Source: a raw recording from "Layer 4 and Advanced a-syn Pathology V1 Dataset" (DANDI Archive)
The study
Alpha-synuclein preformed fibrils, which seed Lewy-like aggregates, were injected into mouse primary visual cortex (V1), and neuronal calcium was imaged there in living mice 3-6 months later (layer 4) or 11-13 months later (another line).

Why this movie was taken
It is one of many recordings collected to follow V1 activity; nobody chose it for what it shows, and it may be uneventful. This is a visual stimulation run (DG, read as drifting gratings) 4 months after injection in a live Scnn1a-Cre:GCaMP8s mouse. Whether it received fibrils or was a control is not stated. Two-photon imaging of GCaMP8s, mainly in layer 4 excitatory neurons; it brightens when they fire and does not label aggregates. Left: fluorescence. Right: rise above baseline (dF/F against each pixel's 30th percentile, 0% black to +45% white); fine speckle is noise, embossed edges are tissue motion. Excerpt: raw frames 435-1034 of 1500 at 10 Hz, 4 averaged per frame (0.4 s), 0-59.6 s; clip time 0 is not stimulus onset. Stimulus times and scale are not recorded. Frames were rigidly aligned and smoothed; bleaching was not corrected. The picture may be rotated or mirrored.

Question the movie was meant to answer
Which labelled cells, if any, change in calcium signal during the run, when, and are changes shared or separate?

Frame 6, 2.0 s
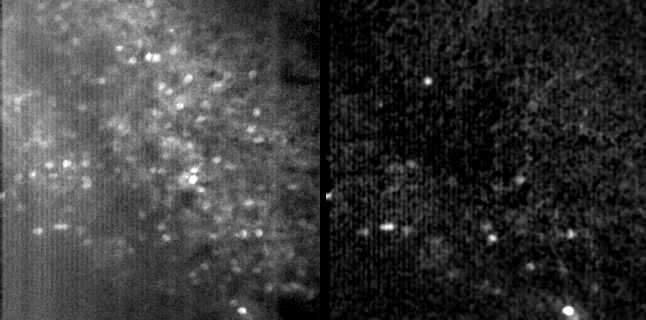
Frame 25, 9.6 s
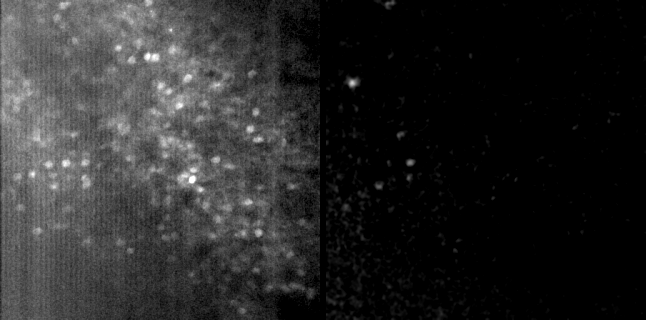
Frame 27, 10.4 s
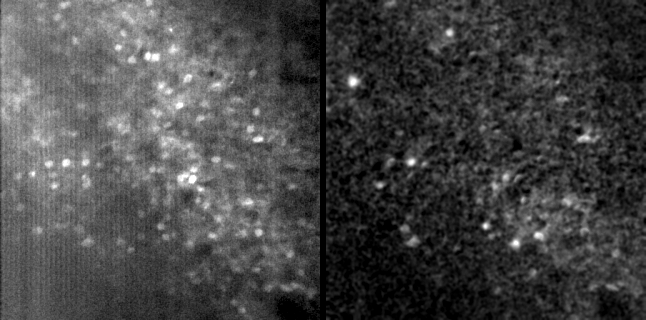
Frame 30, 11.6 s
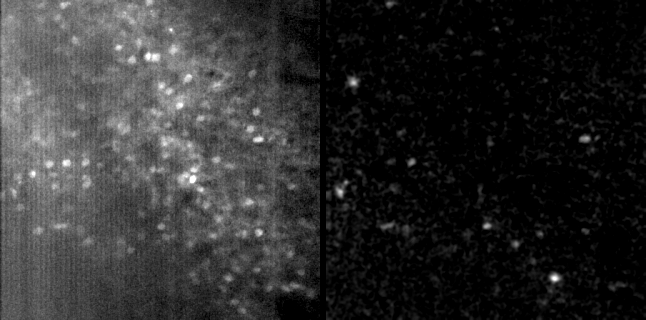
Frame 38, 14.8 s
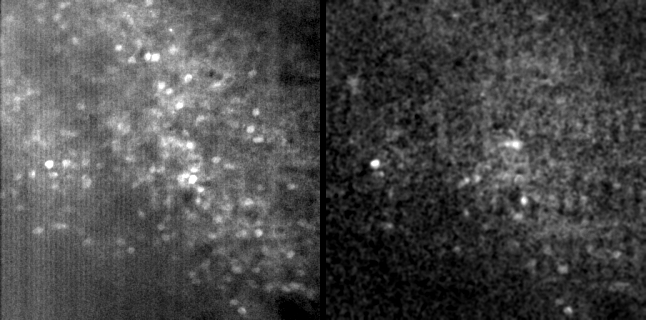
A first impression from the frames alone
One neuron repeatedly brightens in the declining or low phase of the shared cycle (candidate anti-phase or OFF-type cell). Seen: the same soma is raised at about 0.8-1.6, 4.8, 25.2, 32.8 and 37.2 s. At 25.2 and 37.2 s it stands out while nearly the whole field is below baseline, and at 32.8 s the broad rise has just ended. Folded on the 4.0 s cycle these times all fall at about 0.8-1.6 s, just before or at the usual low (about 1.6 s), whereas the large broad rises peak at about 2.4-4.0 s. The notes treat these as unrelated small bursts. It is silent in other lows shown (13.6, 45.6, 57.6 s), so it may need a particular grating. Inference: an OFF or end-of-stimulus response, rebound after inhibition is withdrawn, or tuning to a late part of the stimulus. Only a handful of events support this.

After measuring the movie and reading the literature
One visual neuron tends to fire off-beat
In a mouse visual cortex showing a roughly four-second rhythm, one neuron's six detectable bursts, only two of them strong, came at about the same point of the cycle, away from the shared peak; stimulus times are unknown, so it cannot be called an 'OFF' cell.

Two limits come first. Stimulus times are not stored, so whether this is an OFF response cannot be tested. And without neuropil subtraction, once the first two cycles are dropped, the cell's locking is not convincing (p=0.08).

The cell itself is real. Its signal sits on one compact spot at every time checked, stands well above a local ring in two bursts, and is not explained by motion, saturation or repeated frames.

The field rises and falls every 4.00 s, lowest on average at phase 1.6 s. One other mouse shown gratings has a clear 3.97 s cycle; the other three gratings runs do not, and the spontaneous run has 0 of 120 locked raw traces. That this is the stimulus cycle is inferred.

The boldest claim kept is narrow: in this one cell, 6 of 6 events at subtraction weight 0.43 fall at phase 0.4-1.2 s. Only two are strong. With both strong cycles removed, the fitted-weight trace keeps its preference (p=0.007, uncorrected) and ranks 101st of 102 cells. Its per-cycle maximum falls at 0.8-1.6 s in 12 of 15 cycles at fitted weight but 8 of 15 raw.

Could subtraction have made this? Full subtraction can: silent surrogate cells look off-phase in 18-95% of runs for contamination 0.7 to 0, so those p-values are discarded. The fitted weight does so in 0-0.5%, and in 0 of 102 neuropil patches, against 6 of 102 cells. A fixed 0.43 could mislead if true contamination were near zero (38%). Neuropil driven by gratings and leaking into cell bodies is documented in mouse V1.

The first reader's picture of a cell firing while the field is dark is mostly wrong for the strong bursts: the field was then about 5-6% above baseline at 1.6 and 5.6 s. Only 25.2 and 37.2 s are clear lows, and those events are weak. The claim holds for average phase only.

The same cell could not be found in two other runs of this mouse. Firmly off-phase multi-event cells were 3 of 35 in the other mouse with a clear cycle and 0 of 41 in the spontaneous run: small numbers, and no class is claimed.

The best account is one neuron with different timing from its neighbours, as visual cortex is known to contain; late reactivation after a grating flash is the nearest paper opened. Chance with selection remains a serious rival, because the uncorrected p would not survive a search over 102 cells and the excerpt holds 15 cycles. Cause is untested. No source paper was found, and nothing ties the cell to alpha-synuclein. Interest is low.

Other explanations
1. Chance alignment plus selection among about 100 cells: about 22%. For: two strong bursts, raw event R=0.20, p=0.007 uncorrected. Against: later cycles, without the strong bursts, still give rank 100-101 of 102 raw and fitted.
2. Over-subtraction of a rhythmic ring: about 15%, only for the weak events. For: weight 1 creates false off-phase cells (surrogates 18-95%; 4 of 102 patches) and a fixed 0.43 does so in 38% if true contamination is zero, 10% if 0.2; raw off-phase cells are only 2 of 102, this cell not among them. Against: fitted weight gives 0-0.5% in surrogates; the raw fold of the last 13 cycles peaks at 0.8 s (+9.7%, ring +0.8%).
3. Orientation tuning or drift phase while a grating is on: a sub-case of the best explanation, not separable without stimulus times. No grating order shorter than 13 cycles shows: population lag correlations were not positive at 3-12 cycles.
4. Motion or focus: about 3%; shifts at events 0.4 px or less, compact soma.
5. Fibril effect: about 2%, untestable; treatment not stated.

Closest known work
Nearest opened: PMC4537103 (passages read): awake mouse V1 neurons reactivate hundreds of ms after a grating flash, for about 2 s. Same: V1 firing later than the first response. Differs: L2/3, Fura-2, known flash times, a population effect. Left as new: only that one cell in this recording prefers a different phase from its field.
PMC5519560 (passages read): gratings strongly drive V1 neuropil, which contaminates somata (scale about 0.6). Same: shared signal and need for correction. Differs: L2/3; no off-phase cell in the passages read.
PMC7092962 (opened; only discussion and reference passages matched): grating responses by depth to layer 4; no offset timing seen.
PMC8643497 (passages read): two-photon imaging after striatal alpha-synuclein seeding; no gratings result seen.
PMC6971207 (abstract only): layer 4 imaging with phase-reversing gratings; different question.
That V1 has offset-responsive and diversely timed cells is established knowledge; no paper showing it was opened here.

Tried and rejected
Weight-1 subtraction phase maps rejected as evidence: surrogate silent cells reproduce off-phase timing. Off-phase class claim rejected: 2 of 102 cells raw. Same-cell tracking failed. Repeating grating order not seen. Event histograms in a check use 0.5 s bins on 0.4 s samples, so bin heights were not used. Raw traces cannot separate a cell from neuropil: in a check, 85 of 120 patches were locked too.
PROCESSING: 0.4 s averaging limits phase to ten steps but cannot create locking; the per-pixel 30th-percentile baseline scales size, not timing; display contrast and 8-bit rounding add noise; the excerpt (600 of 1500 frames, 15 cycles) matters most, because both strong bursts are in its first 6 s and the rest of the run could dilute the effect.

